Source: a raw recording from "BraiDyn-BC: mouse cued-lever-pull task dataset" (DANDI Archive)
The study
Water-restricted, head-fixed mice learned over 15 sessions to pull a lever with the right forelimb within 1 s of a tone and hold it for water. Imaging was combined with behavioural recording to relate cortex-wide activity to movement and learning.

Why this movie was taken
One of many session recordings, not chosen for its content. Female VGluT1-Cre::Ai162 mouse VG1-GC#99, 148 days old, awake, training day 14 (46 of 220 trials rewarded). GCaMP6s in excitatory neurons reports population calcium, imaged through intact skull. Olfactory bulbs top, visual cortex bottom, left hemisphere left. Left panel: blue-excited fluorescence, fixed contrast. Right: blue minus violet dF/F against each pixel's 25th percentile in the clip, -9.5% (black) to +31.6% (white); some blood-flow signal remains on vessels. Excerpt 0-59.4 s, 199 frames, each averaging 9 raw frames (about 0.3 s), blurring fast events. Motion-corrected by the authors; no bleaching correction; spatial scale not recorded. Tones (0.2 s): 3.9, 11.5, 16.2, 20.9, 27.4, 32.8, 39.2, 44.2, 48.8, 53.4 s (missed), 58.3 s (pull too short); no water. Lever pulls: 5.4-5.8, 7.5-7.8, 22.7-23.4, 23.8, 28.4, 28.8-29.2, 35.2, 40.6-40.9, 59.1 s. Licks: 4.2-5.1, 21.3-22.2, 27.7-28.5, 39.6-40.2, 58.7-59.3 s. Load-sensor movement (2 s bins) is highest at 4-6, 28-30, 40-42 s.

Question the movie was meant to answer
How, if at all, does activity across dorsal cortex vary with tones, pulls, licks and body movement?

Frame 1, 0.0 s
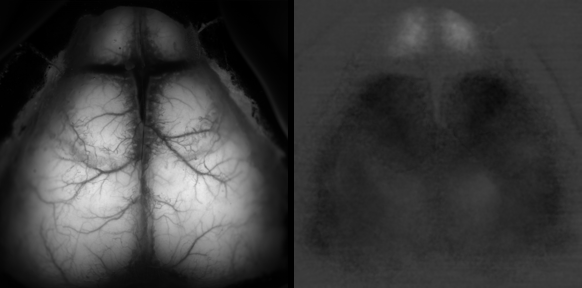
The dorsal cortex of an awake mouse is seen through intact skull, with the paired olfactory bulbs in front, then frontal and motor areas, somatosensory cortex behind and lateral to them, and retrosplenial and visual cortex at the back. Excitatory neurons carry GCaMP6s, which brightens when spiking and synaptic input let calcium in, so each pixel pools many cells and their processes, weighted toward upper layers. Surface veins and the midline sinus absorb light and stand out dark. In other work, a learned forelimb pull engages motor and somatosensory cortex, while licking and body movement recruit much wider territory. The clip can test how tones, pulls, licks and movement map onto this sheet, although every trial in it goes unrewarded.

At the start, before any listed tone, pull or lick, the neocortex is quiet. Frontal-motor cortex on both sides lies below its own low-end baseline, and lateral cortex is also low. A medial posterior patch, probably parietal or retrosplenial, sits slightly higher, more clearly in the right hemisphere. Both olfactory bulbs are well above baseline, perhaps from sniffing-driven input, though breathing was not given here and residual blood-flow signal could contribute. Bulb and cortex are therefore in different states.

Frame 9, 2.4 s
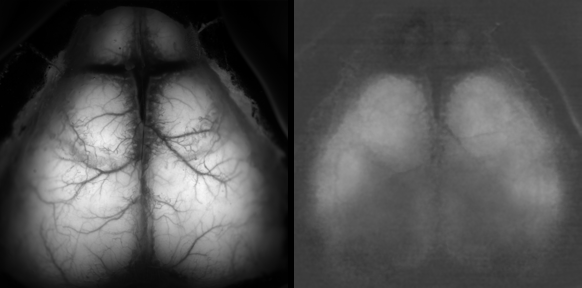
Excitatory populations in frontal and lateral cortex fire in two bilateral bouts before any listed tone, pull or lick, so none of those events is needed to recruit motor cortex. The first, at 0.3 s, lifts an anterolateral strip of frontal-motor and adjoining sensory cortex in both hemispheres, spares medial cortex, and has largely faded by 0.9 s. The second builds from 1.2 s and is strong by 2.1 s. It now includes medial frontal-motor cortex and a lateral, probably face or whisker, somatosensory band, which is still brightening at 2.4 s as frontal cortex eases slightly.

The near-mirror symmetry suits callosal coupling or shared thalamic or arousal drive better than a command for the right forelimb alone. Unrecorded whisking or facial movement could explain the sensorimotor pattern; internally generated activity is the alternative. Visual cortex does not join: it dips repeatedly, at 0.9, 1.5 and 2.1 s, with brief returns to baseline between. The bulbs fall from 6-7% to around baseline or below as the bouts develop, so they move opposite to frontal cortex.

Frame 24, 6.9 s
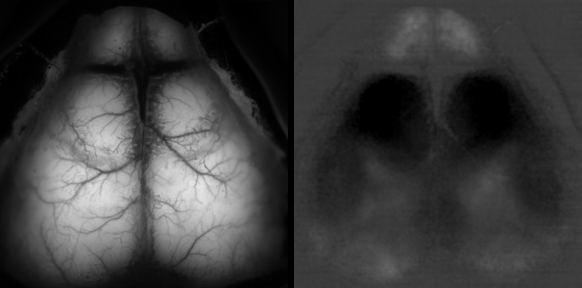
As licking begins, the cortex moves from frontal bouts to a posterior, bilateral state. The second bout fades at 2.7 s, but medial frontal-motor cortex and paired lateral foci, probably face or whisker cortex, rise again while parietal cortex dips. By 3.6 s retrosplenial and visual cortex have joined, all before the 3.9 s tone. Licking starts 0.3 s after that tone. By 4.5 s excitatory populations in a medial parietal or hindlimb-trunk region, visual cortex and lateral sensory cortex are active, as are the bulbs. Tone, licking and body movement coincide; postural feedback plus arousal could drive the state, with sniffing adding bulb input.

The parietal patches peak during the 5.4-5.8 s pull, which came too late for reward. They are stronger on the right, ipsilateral to the pulling limb, so this is not a simple contralateral forelimb response. Frontal-motor cortex falls below baseline during the pull and is deepest at 6.6-6.9 s as posterior activity collapses. The blue-excited signal falls there too, while the violet reference implied by the two panels rises, so extra blood absorption does not explain the trough; reduced firing is likelier, though the subtraction deepens it. The midline vessels, which hold no neurons, brighten from 4.2 s, so some vascular signal remains.

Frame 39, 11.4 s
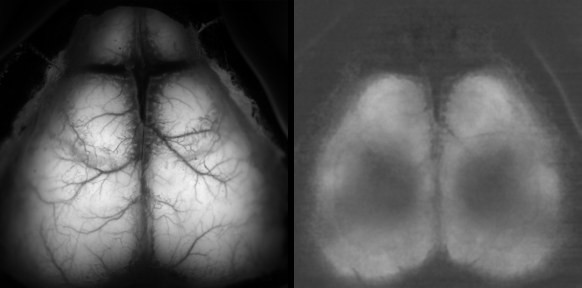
Around the second, unprompted pull (7.5-7.8 s), excitatory activity returns across the posterior movement-associated territory. Visual cortex leads at 7.5 s; by 7.8 s parietal or hindlimb-trunk cortex is up on both sides too, and frontal-motor cortex has climbed out of its trough. A small focus in left somatosensory cortex, contralateral to the limb, hints at forelimb feedback, but the right patch is broad too. The response reaches only about a third of the earlier one and has nearly gone by 8.4 s.

With no listed event after that, the cortex flips back to frontal bouts. Anterolateral frontal cortex fires from 8.7 s and peaks at 9.3 s. Activity at 9.9-10.2 s spans frontal, retrosplenial and visual cortex, contracts at 10.5 s, returns in anterolateral frontal and visual cortex at 10.8 s, then broadly and more strongly at 11.4 s. The parietal patches stay relatively low throughout. The 11.5 s tone is not needed to explain that surge, given its precursors. Internal or arousal-linked fluctuation is likely, or unrecorded facial movement.

The bulbs rebound modestly with the pull, to about 5%, and fall as frontal bouts begin, again moving opposite to frontal cortex.

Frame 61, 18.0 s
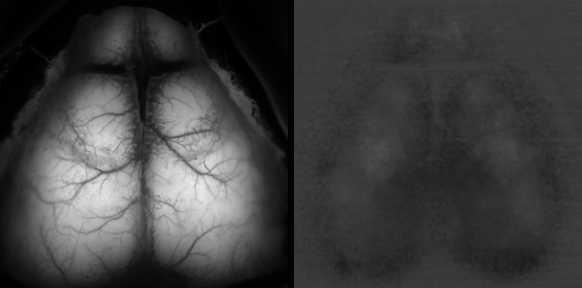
Excitatory cortex keeps cycling through distinct bilateral networks without a pull or lick. Just after the 11.5 s tone the frontal-retrosplenial-visual surge spreads into parietal cortex, with brighter midline veins, at 11.7 s. It then narrows to paired foci in lateral sensorimotor cortex, probably face or forelimb, strongest at 12.3 s, as the bulbs rise. Tone-cued whisking, sniffing or facial movement fits this better than a simple auditory response. By 13.2-13.5 s anterolateral frontal cortex is below baseline while a medial strip stays up, and a new frontal bout peaks at 14.1 s.

At 14.7 s medial frontal, retrosplenial and visual cortex rise together while somatosensory cortex stays low, a pairing that suggests a shared midline association network. A posterolateral edge focus, stronger on the left, may be auditory or temporal cortex, yet no tone is near.

Frontal cortex then makes its strongest surge so far, building from 15.3 s and already near its peak at 15.9 s, before the 16.2 s tone. It collapses by 16.8 s as the bulbs rise to about 5%. Parietal and visual cortex do not follow, but paired anterolateral frontal-sensorimotor strips fire again at 17.1-17.7 s, too late to attribute to the tone. At 18.0 s only faint somatosensory patches remain, and the bulbs are also low, so their inverse relation to frontal bouts is not strict.

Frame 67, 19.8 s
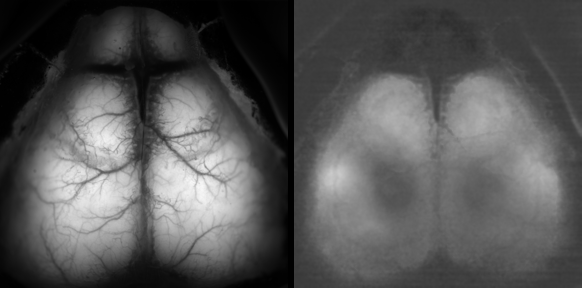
Excitatory cortex fires two bilateral bouts, the second spreading into a near cortex-wide state, with no pull or lick and before the 20.9 s tone. Frontal-motor cortex starts the first at 18.3 s while visual and parietal cortex sit below baseline. Lateral somatosensory cortex, probably face or whisker, joins by 18.6 s, and by 18.9 s little remains but a left lateral focus. That drop is fast for GCaMP6s, so residual non-calcium signal may contribute.

The second bout is stronger. Anterolateral cortex leads at 19.2 s, and activity reaches medial and left posterolateral cortex at 19.5 s, then retrosplenial and visual cortex on both sides by 19.8 s. This front-to-back order could reflect corticocortical recruitment or staggered thalamic and arousal drive; unrecorded whisking might explain the bright lateral foci. Paired parietal or hindlimb-trunk patches stay relatively low, supporting their closer link to body movement. The bulbs dip again as frontal activity peaks.

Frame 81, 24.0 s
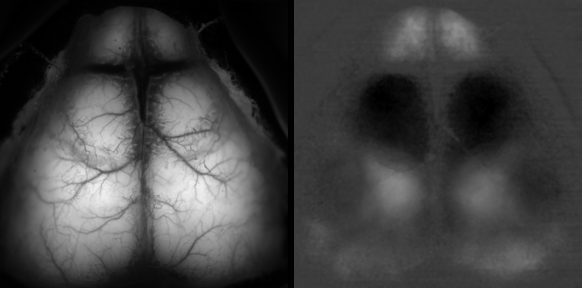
Licking and then pulling accompany a return to the posterior state, repeating the 4-8 s sequence. The frontal bout peaks at 20.4-20.7 s with visual cortex up, before the 20.9 s tone. Licking starts 0.4 s after the tone, much as before; in that same 21.3 s frame frontal activity has fallen, while paired parietal or hindlimb-trunk patches, the bulbs and the midline veins rise. The tone, licking and arousal are confounded, and the venous change shows that some of this onset is vascular.

The patches are already strong, and about equal, at 22.5 s, before the pull, so the pull did not start them. As it begins they grow by about a third, and right forelimb somatosensory cortex roughly doubles. The left patch then holds while the right fades, and is clearly stronger at 23.4 s. This suggests contralateral forelimb drive or feedback added to a bilateral movement state, unlike the right-biased response at 5.4-5.8 s. Both patches are fading by 24.0 s.

Frontal-motor cortex sinks below baseline from 23.1 s and is still deepening at 24.0 s. The blue-excited signal falls while the implied violet reference rises, so extra blood absorption is a poor explanation; reduced population firing is likelier, though this cannot show that motor cortex is silent.

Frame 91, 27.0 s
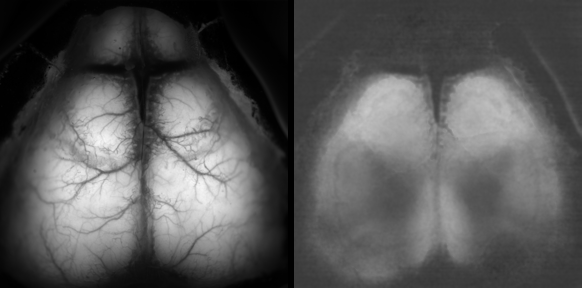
With licking and pulling over, excitatory cortex leaves its posterior state and returns to the frontal-midline pattern, ending in a frontal, lateral and retrosplenial surge before the 27.4 s tone. First the parietal or hindlimb-trunk patches collapse and the frontal trough deepens and extends laterally by 24.6 s, so the deepest point follows the pulls. Medial frontal cortex then climbs above baseline by 24.9 s, together with retrosplenial cortex. That 0.3 s recovery is too fast for blood volume alone, so returning population firing probably drives it.

Frontal activity stays weak until 26.7 s, apart from brief rises, the one at 26.1 s joined by bilateral lateral, probably face or whisker, cortex. The hemispheres are not fully matched: a posterolateral focus, perhaps auditory or temporal cortex, glows on the left from 25.5 s, and left visual cortex rises alone at 26.7 s. By 27.0 s frontal-motor, retrosplenial and lateral cortex are all strongly up, while the parietal patches and bulbs stay low, as in earlier bouts. Frontal surges have now repeatedly come just before tones; anticipation is possible, as is a shared dependence on a still period, but such bouts are frequent enough for coincidence.

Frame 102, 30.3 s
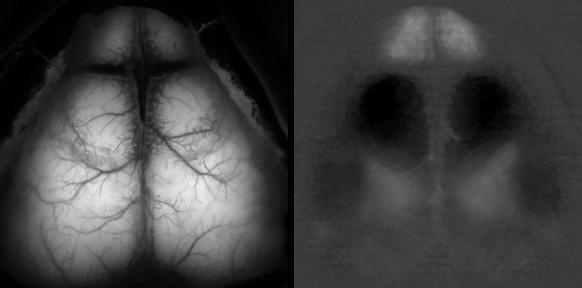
Licking, pulling and strong body movement accompany the most extensive posterior response so far. Frontal-motor activity halves by 27.3 s, around the tone and before licking. At 27.6-27.9 s, as licking starts 0.3 s after the tone, most of the cortex brightens together with the midline veins, which hold no neurons and reach their strongest signal so far; part of this onset is therefore vascular. By 28.2 s, before the 28.4 s pull, excitatory populations in the paired parietal or hindlimb-trunk patches, visual cortex and the bulbs are strongly active. The patches peak around 28.8-29.4 s after the veins have dimmed, and the blue-excited signal is bright there too, so firing is the likelier source. Postural feedback and arousal probably dominate: the right patch is at least as strong as the left until both saturate the display, so the left bias at 23.4 s was not a consistent pull signature.

Frontal-motor cortex stays slightly above baseline through the pulls and drops far below it only at 29.7-30.3 s, as the patches collapse. The blue-excited signal falls while the implied violet reference rises, so reduced firing explains this better than delayed blood absorption. The bulbs outlast the cortical response, perhaps through continued sniffing.

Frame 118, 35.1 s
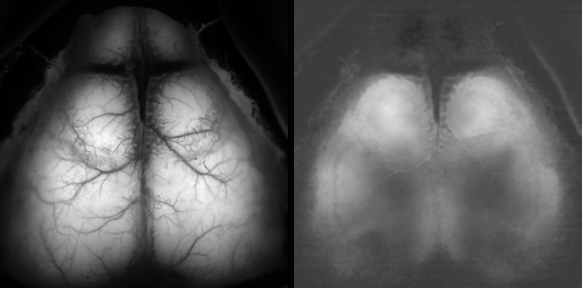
After the movement, excitatory cortex leaves its posterior state, returns to it briefly without a lick or pull, then passes into a frontal-midline surge. By 31.2 s the parietal or hindlimb-trunk patches and bulbs have faded, and the frontal trough has spread laterally. Medial frontal cortex is above baseline by 31.5 s and leads a weak cortex-wide rise at 31.8 s, a recovery too fast for blood volume alone.

Parietal cortex and the bulbs are then up at 32.1 s, and visual cortex peaks on both sides at 32.4 s, more strongly on the right, while frontal cortex falls. This burst precedes the 32.8 s tone, so the tone did not start it; load-sensor movement is above the session average at 32-34 s, so body movement is a good candidate. It has nearly gone by 33.6 s, and the tone is followed by decline in every region.

Paired frontal and lateral foci appear at 33.9 s. Medial frontal, lateral somatosensory and retrosplenial cortex then rise and fall weakly around 34.5 s and surge strongly at 35.1 s, around the 35.2 s pull. The slightly stronger left frontal focus could reflect contralateral forelimb preparation or execution. Unlike earlier pulls, this one begins with a frontal surge and low parietal patches, but similar surges occurred without pulling.

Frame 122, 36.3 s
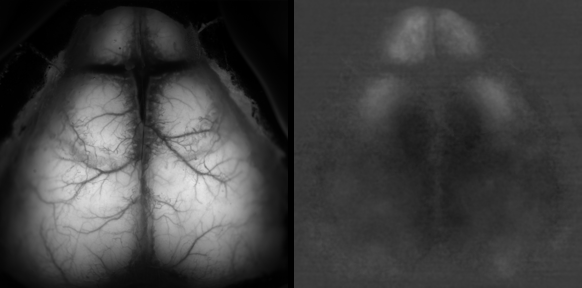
Around the 35.2 s pull, the frontal-midline surge becomes a brief cortex-wide event that moves front to back. By 35.4 s excitatory populations in the parietal and visual territories have joined on both sides, so even this frontal-led pull reaches the posterior territory within about 0.3 s. Frontal activity fades first; at 35.7 s posterior visual cortex is the strongest region, and small paired parietal foci stand out, slightly brighter on the left. Limb feedback could add to that left focus, but corticocortical spread or an arousal wave explains the bilateral sequence equally well. Bright midline vessels at 35.4 s, and a collapse by 36.0 s that is fast for GCaMP6s, suggest some non-calcium signal.

The bulbs rise as the cortex falls and remain high at 36.3 s, when paired anterolateral frontal foci fire beside a medial frontal-motor trough. No lick or pull accompanies them, and frontal cortex is clearly not behaving as one unit.

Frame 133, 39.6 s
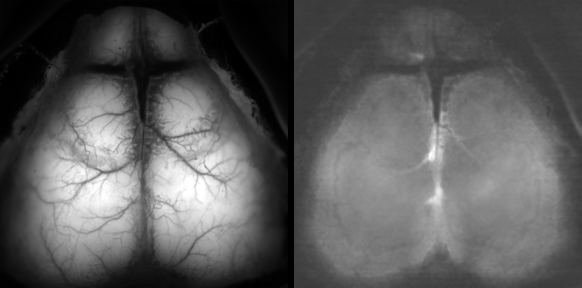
Excitatory cortex runs through its frontal-midline cycle again, then shifts toward the posterior state as licking begins. The anterolateral foci spread medially by 36.9-37.2 s while parietal or hindlimb-trunk cortex falls below baseline, and a right lateral focus, probably whisker or secondary somatosensory cortex, appears alone. Lateral cortex joins on both sides by 37.5 s. After a partial contraction at 37.8 s, anterolateral frontal cortex makes the strongest frontal burst of this stretch at 38.1 s; visual cortex peaks as it fades at 38.4 s, more on the left. Frontal, lateral and retrosplenial cortex surge together at 39.0 s, with no lick or pull and beginning before the 39.2 s tone.

By 39.6 s, as licking starts 0.4 s after the tone, frontal cortex has eased from that surge while the parietal territories have filled in and the bulbs begin to rise. Tone, licking and arousal cannot be separated here, but licking at this short delay now recurs after several tones. The midline sinus and its tributary veins brighten most, although they contain no neurons, as at earlier lick onsets. A venous blood change tied to movement probably inflates this near-uniform rise; the regional shift is safer evidence of firing than its size.

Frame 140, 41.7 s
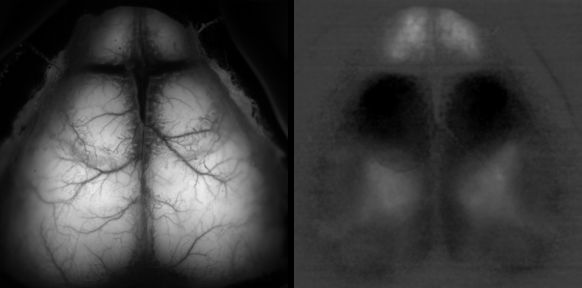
Licking, pulling and strong body movement again accompany the posterior state, and its balance shifts between hemispheres at the pull. Excitatory activity fills an oblique band in the right parietal or hindlimb-trunk territory by 39.9 s. At 40.2 s, before the pull, the band's anterolateral end, perhaps forelimb cortex, is the strongest site; left-limb or postural movement could explain this. As the pull begins in the 40.5 s frame, the left parietal patch catches up and slightly overtakes the right, and it leads through 40.8 s, as at 23.4 s. That fits right-limb drive or feedback added to a bilateral movement state, but the right-biased pulls make it an inconsistent signature.

The midline vessels dim by 40.2 s while the patches grow, so the venous transient cannot explain them; local firing is more likely. The bulbs peak with the patches and outlast them.

Frontal-motor cortex falls to baseline during the pull, drops below it just afterwards at 41.1 s, and deepens to 41.7 s as posterior activity collapses. Its blue-excited signal falls while the implied violet reference rises, so suppression fits better than blood absorption, although the subtraction deepens the trough.

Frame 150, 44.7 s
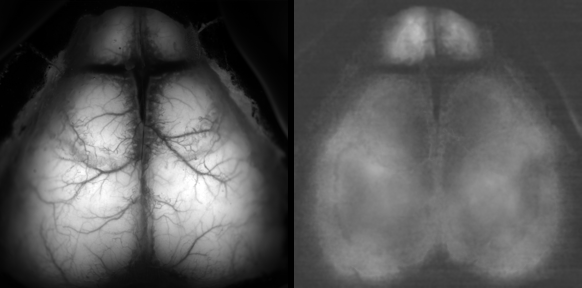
After the movement, excitatory cortex again drops its posterior state, runs through the frontal-midline cycle, and then shifts back towards posterior and lateral cortex without a lick or pull. The frontal trough deepens and spreads laterally at 42.3 s as the parietal patches and bulbs fade, then largely lifts by 42.6 s, too fast for blood volume alone. At 43.2 s medial frontal, retrosplenial, visual and lateral cortex are up together around low parietal foci, supporting a shared midline network. Anterolateral frontal cortex then takes over, peaking at 44.1 s, around the 44.2 s tone but building since 43.2 s.

The bulbs start to rise at 44.4 s and reach 12-17% by 44.7 s, 0.5 s after the tone, while frontal activity eases and lateral, parietal and visual cortex increase. Licking and pulling are therefore not required for this shift. Bulb rises have now followed unlicked tones at 11.5 and 16.2 s as well, so a tone-cued sniff or orienting response is a good candidate; load-sensor movement is slightly raised, so small movements remain possible. A focus in left somatosensory cortex, perhaps forelimb, hints at limb movement. The midline sinus is not especially bright, so venous signal inflates this rise less than at 39.6 s.

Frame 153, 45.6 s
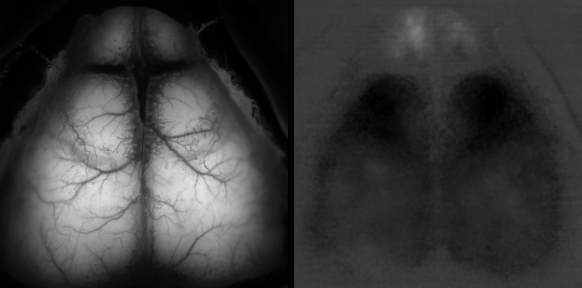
Excitatory cortex completes the posterior state and drops into a frontal trough, with no lick or pull recorded. At 45.0 s the paired parietal or hindlimb-trunk patches, their anterolateral bands and posterior visual cortex remain active while frontal-motor cortex has already fallen to baseline. The patches then fade together, and by 45.6 s nearly all neocortex is below baseline, deepest in anterolateral frontal cortex on both sides. Medial frontal cortex is relatively spared, as when earlier troughs began to lift.

The trough therefore does not require pulling or licking, although the load sensor is slightly raised and smaller movements cannot be excluded. It follows both the 44.1 s frontal surge and the posterior activity. The blue-excited frontal signal falls by about as much as the corrected one, with no drop in the implied violet reference, so reduced firing explains it better than blood absorption. The small left somatosensory focus lingers weakly without a pull, so such foci are poor evidence of right-limb use. The bulbs fade more slowly than cortex, again outlasting the posterior state.

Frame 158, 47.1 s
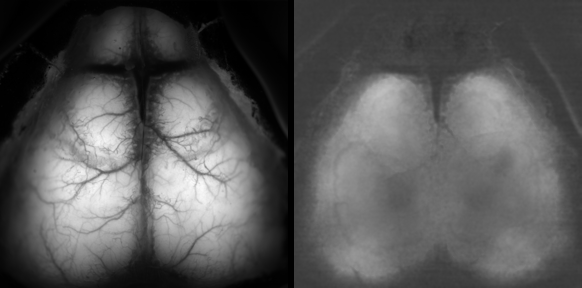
With no tone, lick or pull, excitatory cortex climbs straight out of its trough into another frontal surge, this time starting at both ends of the sheet. By 45.9 s paired anterolateral frontal foci and visual cortex, stronger on the left, are above baseline while somatosensory and parietal cortex between them stay low. Blood volume alone could hardly reverse the trough within 0.3 s, so returning population firing probably contributes.

This pattern holds through 46.2 s. Medial frontal-motor foci then join at 46.5 s, with a brief right posterolateral focus, and by 47.1 s frontal, lateral and visual cortex are all strongly up around relatively low parietal patches. Simultaneous frontal and visual onset suits long-range coupling or shared thalamic or arousal drive better than a front-to-back wave; an unrecorded visual input or whisking is possible. The midline sinus stays dark, so venous brightening does not explain this surge. The bulbs dip as frontal activity builds, as in most earlier bouts.

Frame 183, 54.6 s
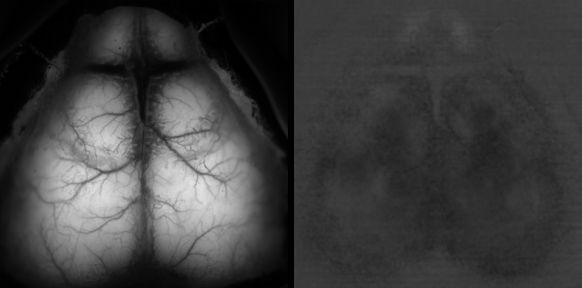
With no pull or lick, excitatory cortex keeps moving between its frontal, midline and posterior patterns and ends in a near cortex-wide trough. Anterolateral frontal and lateral cortex surge strongly at 47.7 s; by 48.3 s medial frontal and lateral bands remain while visual cortex sinks below baseline. After the 48.8 s tone, somatosensory and parietal signals rise from 49.2 s, led by a compact left focus, probably limb somatosensory cortex, and the bulbs follow weakly. A right-limb movement too small to register as a pull could explain it, but tone and arousal remain confounded.

At 50.4 s anterolateral frontal cortex fires while parietal and retrosplenial cortex dip; 0.3 s later retrosplenial cortex swings from below baseline to about 11%, with medial frontal cortex. By 51.0 s paired lateral, probably whisker, cortex has joined this midline network. Frontal activity broadens at 51.9-52.5 s with paired posterolateral, perhaps auditory, foci and low bulbs.

Frontal cortex has waned by 53.1 s, then surges again in the frame containing the missed 53.4 s tone, so a fast tone contribution cannot be excluded. Parietal and visual cortex follow at 53.7 s and the bulbs rise by 54.0 s, a tone-linked order seen before. After an anterolateral burst at 54.3 s, most neocortex is below baseline by 54.6 s. The blue-excited signal falls too, so reduced firing probably contributes.

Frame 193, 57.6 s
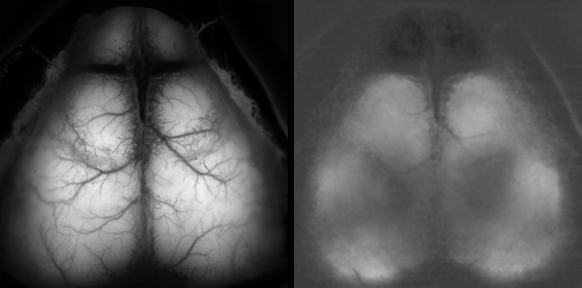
With no tone, lick or pull, excitatory cortex falls to the bottom of its trough and then rebuilds the frontal-midline pattern network by network. At 55.2 s anterolateral frontal and lateral sensorimotor cortex are far below baseline on both sides, while medial frontal cortex is spared and a right visual focus appears. By 55.5 s that focus is stronger and paired medial frontal foci have emerged, with little visual counterpart on the left, so this episode is not fully symmetric; local visual drive is possible.

Anterolateral frontal strips then fire at 56.1 s as visual cortex drops below baseline. This reversal from deep trough to strong activity within 0.9 s is hard to explain by blood volume alone. Activity is nearly cortex-wide by 56.7 s, eases to a medial frontal-retrosplenial ridge at 57.0 s, then returns in frontal, lateral and visual cortex by 57.6 s around low parietal patches. The low bulbs and dark midline sinus match earlier surges. This one precedes the 58.3 s tone by 0.7 s, so the tone cannot have evoked it.

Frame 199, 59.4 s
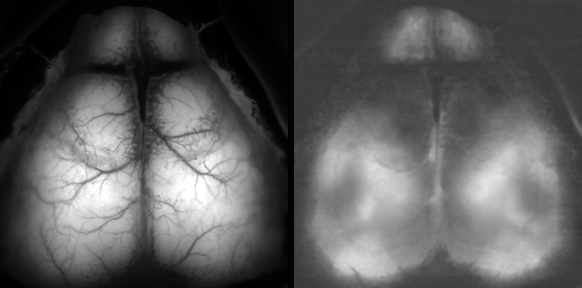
Licking and a short pull accompany the posterior state for the last time. The frontal surge peaks at 57.9 s and is already easing, with visual cortex fading, by 58.2 s, around the tone. Activity is diffuse at 58.5 s. Licking starts 0.4 s after the tone, and by 58.8 s, before the 59.1 s pull, the paired parietal or hindlimb-trunk patches, visual cortex and the bulbs have risen. The right patch keeps strengthening to 59.4 s while the left levels off, so the response is again slightly stronger on the right, which argues against a simple right-forelimb response. The midline vessels brighten with lick onset and have only partly dimmed by 59.4 s, so vascular signal contributes; the distinct patches, bright in blue-excited fluorescence too, still point to local firing.

Frontal-motor cortex declines through the pull but is still slightly above baseline when the clip ends, so no trough is seen here.

Across the clip, every lick bout starts 0.3-0.4 s after a tone, and posterior activity follows licking and movement most consistently, though it can occur without either. The bulbs usually rise within about a second of a tone, even without licks, perhaps through sniffing. Frontal surges recur without listed events, and pulls have no separate signature.

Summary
Excitatory populations across dorsal cortex alternated between two bilateral network states. In one, frontal-motor, lateral sensory and often retrosplenial cortex rose around relatively low parietal or hindlimb-trunk patches, with dim olfactory bulbs (15.9, 27.0, 35.1 s). These surges recurred throughout without needing a lick or pull. In the other, the parietal patches, visual cortex and bulbs rose as frontal-motor cortex fell, mainly around licking and movement (4.8, 22.5, 28.8, 40.8, 59.4 s). Frontal-motor cortex then often sank into a trough as posterior activity collapsed (6.9, 24.6, 30.3, 41.7, 45.6 s), before recovering within a second or two.

The near-mirror symmetry suits callosal, thalamic or arousal drive better than a command to one forelimb. Postural feedback probably feeds the posterior state. The midline veins brightened at each lick onset and at 11.7 and 35.4 s, so part of those near-uniform rises is vascular.

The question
Partly answered. Activity varies most clearly with body movement: parietal signal follows the load sensor closely (r = 0.90 over 2 s bins), whereas anterolateral frontal signal does not (r = -0.22). The same mouse at rest, with no tones or licks, shows a similar posterior state while moving and pulling. Every lick bout here begins 0.3-0.4 s after a tone, so tone, licking and posterior activity are entangled. Tones still leave a mark: after the six tones without licks the bulbs rise about 5 points, against almost none at comparably quiet times (p = 0.003); parietal and visual cortex tend to be higher too, less securely. Pulls have no consistent signature: the left patch leads at 23.4 and 40.8 s, the right at 5.4-5.8 and slightly at 59.4 s, and the 35.2 s pull begins with a frontal surge. With 0.3 s averaging, few pulls and no rewarded trial, cause and learning cannot be tested.

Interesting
1. Frontal surges were building or present just before most tones (for example 15.9, 20.4, 27.0, 39.0, 57.9 s), averaging about 10% against 5% across the clip. Every tone came at least 3.3 s after the last lick or pull, and comparably still moments average 7.6%, so stillness accounts for part of this. Low confidence in anticipation. Align all 220 trials to tones at full frame rate, compare with matched still periods, and vary tone timing.

2. The bulbs rose after most tones, with or without licks (12.3, 16.8, 44.7 s), and often outlasted posterior cortex (30.3, 45.6 s). A tone-cued sniff is a plausible link. They tended to move opposite to frontal cortex here (r = -0.44), but not in this mouse's day-4 clip. Moderate confidence in the pattern, low in its cause. Record breathing and pupil size, and block the nostrils.

3. Frontal troughs were deepest anterolaterally, with medial cortex often relatively spared (45.6, 55.2 s). Blue-excited fluorescence itself fell, and in the troughs after posterior activity the implied violet reference rose, so extra blood absorption does not explain those, though subtraction exaggerates them. Moderate confidence in suppression. Examine the violet channel directly, image GFP control mice, since GFP signals also change with locomotion (PMC12119086), and record spikes in both frontal areas.

